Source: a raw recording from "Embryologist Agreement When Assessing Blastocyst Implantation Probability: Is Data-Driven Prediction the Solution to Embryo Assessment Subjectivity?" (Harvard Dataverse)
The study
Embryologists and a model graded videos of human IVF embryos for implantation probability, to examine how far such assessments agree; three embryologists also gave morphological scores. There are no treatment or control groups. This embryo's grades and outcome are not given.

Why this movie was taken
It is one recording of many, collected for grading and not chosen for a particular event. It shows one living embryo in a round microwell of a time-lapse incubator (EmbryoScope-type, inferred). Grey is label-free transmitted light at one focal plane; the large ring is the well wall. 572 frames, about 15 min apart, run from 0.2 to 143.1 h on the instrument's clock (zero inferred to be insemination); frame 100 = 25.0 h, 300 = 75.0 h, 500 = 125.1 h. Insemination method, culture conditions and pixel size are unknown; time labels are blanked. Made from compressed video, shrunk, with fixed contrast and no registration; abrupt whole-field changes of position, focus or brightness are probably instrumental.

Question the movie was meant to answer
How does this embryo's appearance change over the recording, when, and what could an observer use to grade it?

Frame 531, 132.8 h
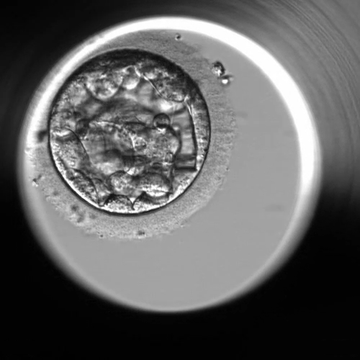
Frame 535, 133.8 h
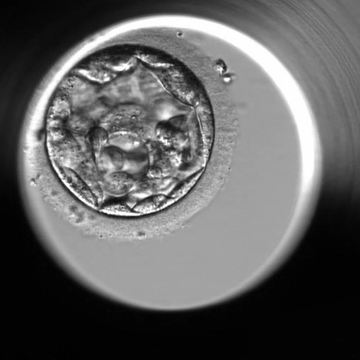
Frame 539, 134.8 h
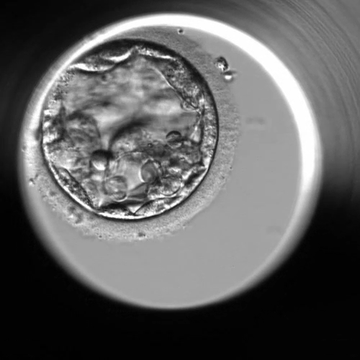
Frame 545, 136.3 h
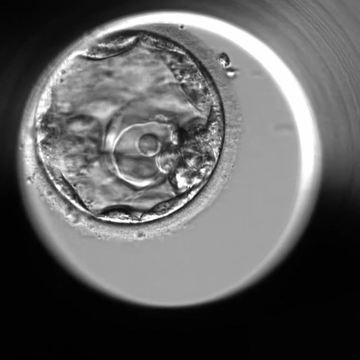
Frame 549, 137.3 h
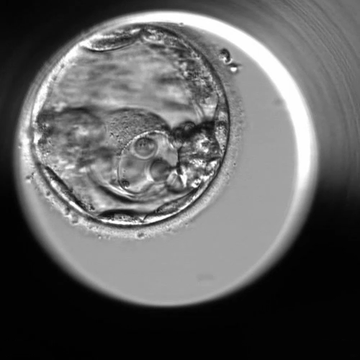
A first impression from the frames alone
Expansion at a nearly steady radial rate until rupture, about three times faster than before the first collapse. Chaining the width changes in the notes (5, 5, 7, 5, 6, 6 and 6% over intervals of 1 to 1.5 h) gives nearly equal increments of radius per hour, roughly 5% of the 132.8 h size. From 125.3 to 129.3 h the rate was under 2% per hour. Linear radius growth is what a roughly constant net fluid influx per unit wall area would give. It is surprising that no slowing is apparent as the zona thins and stretches. Either back-pressure is minor compared with pumping, or pumping rises to compensate. The change of rate across the collapse looks like a switch in pumping, leak or wall compliance (inference). The single plane and rounded values limit this.

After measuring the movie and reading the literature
One human blastocyst widens almost steadily for hours
In one human embryo the width grew at a nearly constant, slightly rising rate for about six hours after two small shrinkages, but the outline could not be measured reliably up to its final collapse, and the same growth law did not hold in a second embryo.

A blastocyst grows by moving fluid into its cavity and pressing on the zona around it. The first reader proposed that this embryo, after one collapse at 131 h, widened steadily until it ruptured, with no sign of resistance, and that the collapse switched the rate threefold.

Two tests go against the wider claim. From frame 557 the embryo overlaps the well wall and the circle fits fail, so growth up to rupture is unmeasured. And linear radius growth was clearly preferred in only 1 of 3 expanding embryos: JGCP follows linear volume after its collapse and later decelerates, while ITWO first accelerates and then fits radius and area equally.

The steady phase in this embryo is real. From 132.8 to 139.0 h the inner zona radius rose from 81 to 109 px at 4.1-4.5 px/h. Linear radius beats linear area and volume, although slight acceleration fits best. Sectors agree, the well rim keeps its size and the oocyte outline drifts by only 0.10 px/h. One focal plane, a missing arc and video compression could bend the curve slightly but could hardly make a 34% rise.

The earlier average rate was 1.2-1.3 px/h, about 3.5 times lower, but the last five frames before the first contraction read 2.43 px/h, which would halve the contrast. There were two small contractions, not one collapse. The rate did not rise after the first and ramped over about two hours after the second. Across 7 contractions in three movies the rate was clearly higher afterwards in 4, within error in 2 and lower in 1. A gradual, stage-linked rise fits best, but a contraction-linked change cannot be excluded.

Late slowing is suggested here: the free inner edge falls from 1.1 to 0.6 px per frame, although one sector is inconsistent and the unreliable circle fits keep rising. JGCP slows from 3.45 to 2.0 px/h before its final collapse, whereas ITWO does not slow before a small contraction. Slowing as a herald of collapse is therefore not established.

Pump, leak, pressure and compliance are untested. The apparent zona shell shrinks as it thins, which might ease resistance, but its outer face is poorly defined.

Nearest known work, PMC8933899, already measures human blastocyst expansion with linear area trends; PMC11595650 adds zona thinning. What remains new is the comparison of growth laws in single embryos, in a very small sample. The source record reports none of this, and the source paper was not found.

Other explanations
1. Contraction itself changes pumping, leak or compliance. For: higher rate after 4 of 7 contractions; JGCP jump at its collapse. Against: lower after main 519, within error at main 524 and ITWO 457; ramp not step in the main embryo. About 0.3. Seven events in three embryos cannot separate it from stage.
2. Refilling of slack space after collapse. For: JGCP is fastest while regaining its old size. Against: the main embryo regains its earlier 81 px by frame 531 and keeps 4.1-4.5 px/h well beyond it. Does not explain the main run.
3. Back-pressure negligible throughout, or pumping rising to compensate (the first reader's alternatives). For: no slowing in 531-556. Against the first: JGCP falls to 1.99 px/h before collapse and the main embryo's free edge slows late; a growing leak would look the same. Neither can be tested from an outline.
4. Artefact of one focal plane, flattening or the well wall. For: embryo leans on the wall; outline overlaps the rim and is non-circular after about 557; 130 degrees of arc is always left out. Against for 531-556: sectors agree, rms below 0.9 px, rim constant. It could produce a small curvature or the late slowing, hardly a 34% rise in radius.
5. More, or more active, trophectoderm cells. Cells could not be counted; compatible with the favoured view.

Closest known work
Nearest: PMC8933899 (opened, passages). Same: hourly area of human EmbryoScope blastocysts from full blastocyst formation, expansion rate, linear trend lines (Fig. 3 caption). Differs: group area trends, end-to-end rate stated to be independent of collapses; no comparison of radius, area and volume laws and no pre/post-collapse rates in the passages read. What is left as new: that law comparison in single embryos and rates either side of contractions.
PMC11595650 (opened, passages): AI tracking of zona-bounded area, embryo area and zona thickness every 30 min for 5 h; faster expansion and thinning in competent embryos. Differs: group comparison, 5 h, no growth law seen.
PMC6334947 (opened, passages): after thawing, early expansion rate correlates with trophectoderm cell number; proposes that more cells draw in more water. Differs: area rate over 4 h.
PMC6993169 (opened, passages): collapse means more than 50% volume loss, less is contraction; by that rule both main-movie events are contractions.
PMC6773445 (abstract only, a check, not opened): zebrafish ear, pressure inhibits fluid transport.

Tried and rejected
Ellipse fit with one sector left out: unstable after frame 557. Circle fits 557-566: overlays wrong, not used. Ray-by-ray tracking: late circle fits poor (rms up to 3.6 px) and outer fits poor throughout, so only local edge speeds used. Zona shell volume: erratic late. XEIC: fit jumps, used only for absence of sustained growth. My own first reading that linear radius growth repeats in JGCP and ITWO: rejected by the model test. Late opposing-edge diameters were only inspected by eye in kymographs, not measured. Searches for lumen-pressure and hydraulic-oscillation papers did not return the expected works.

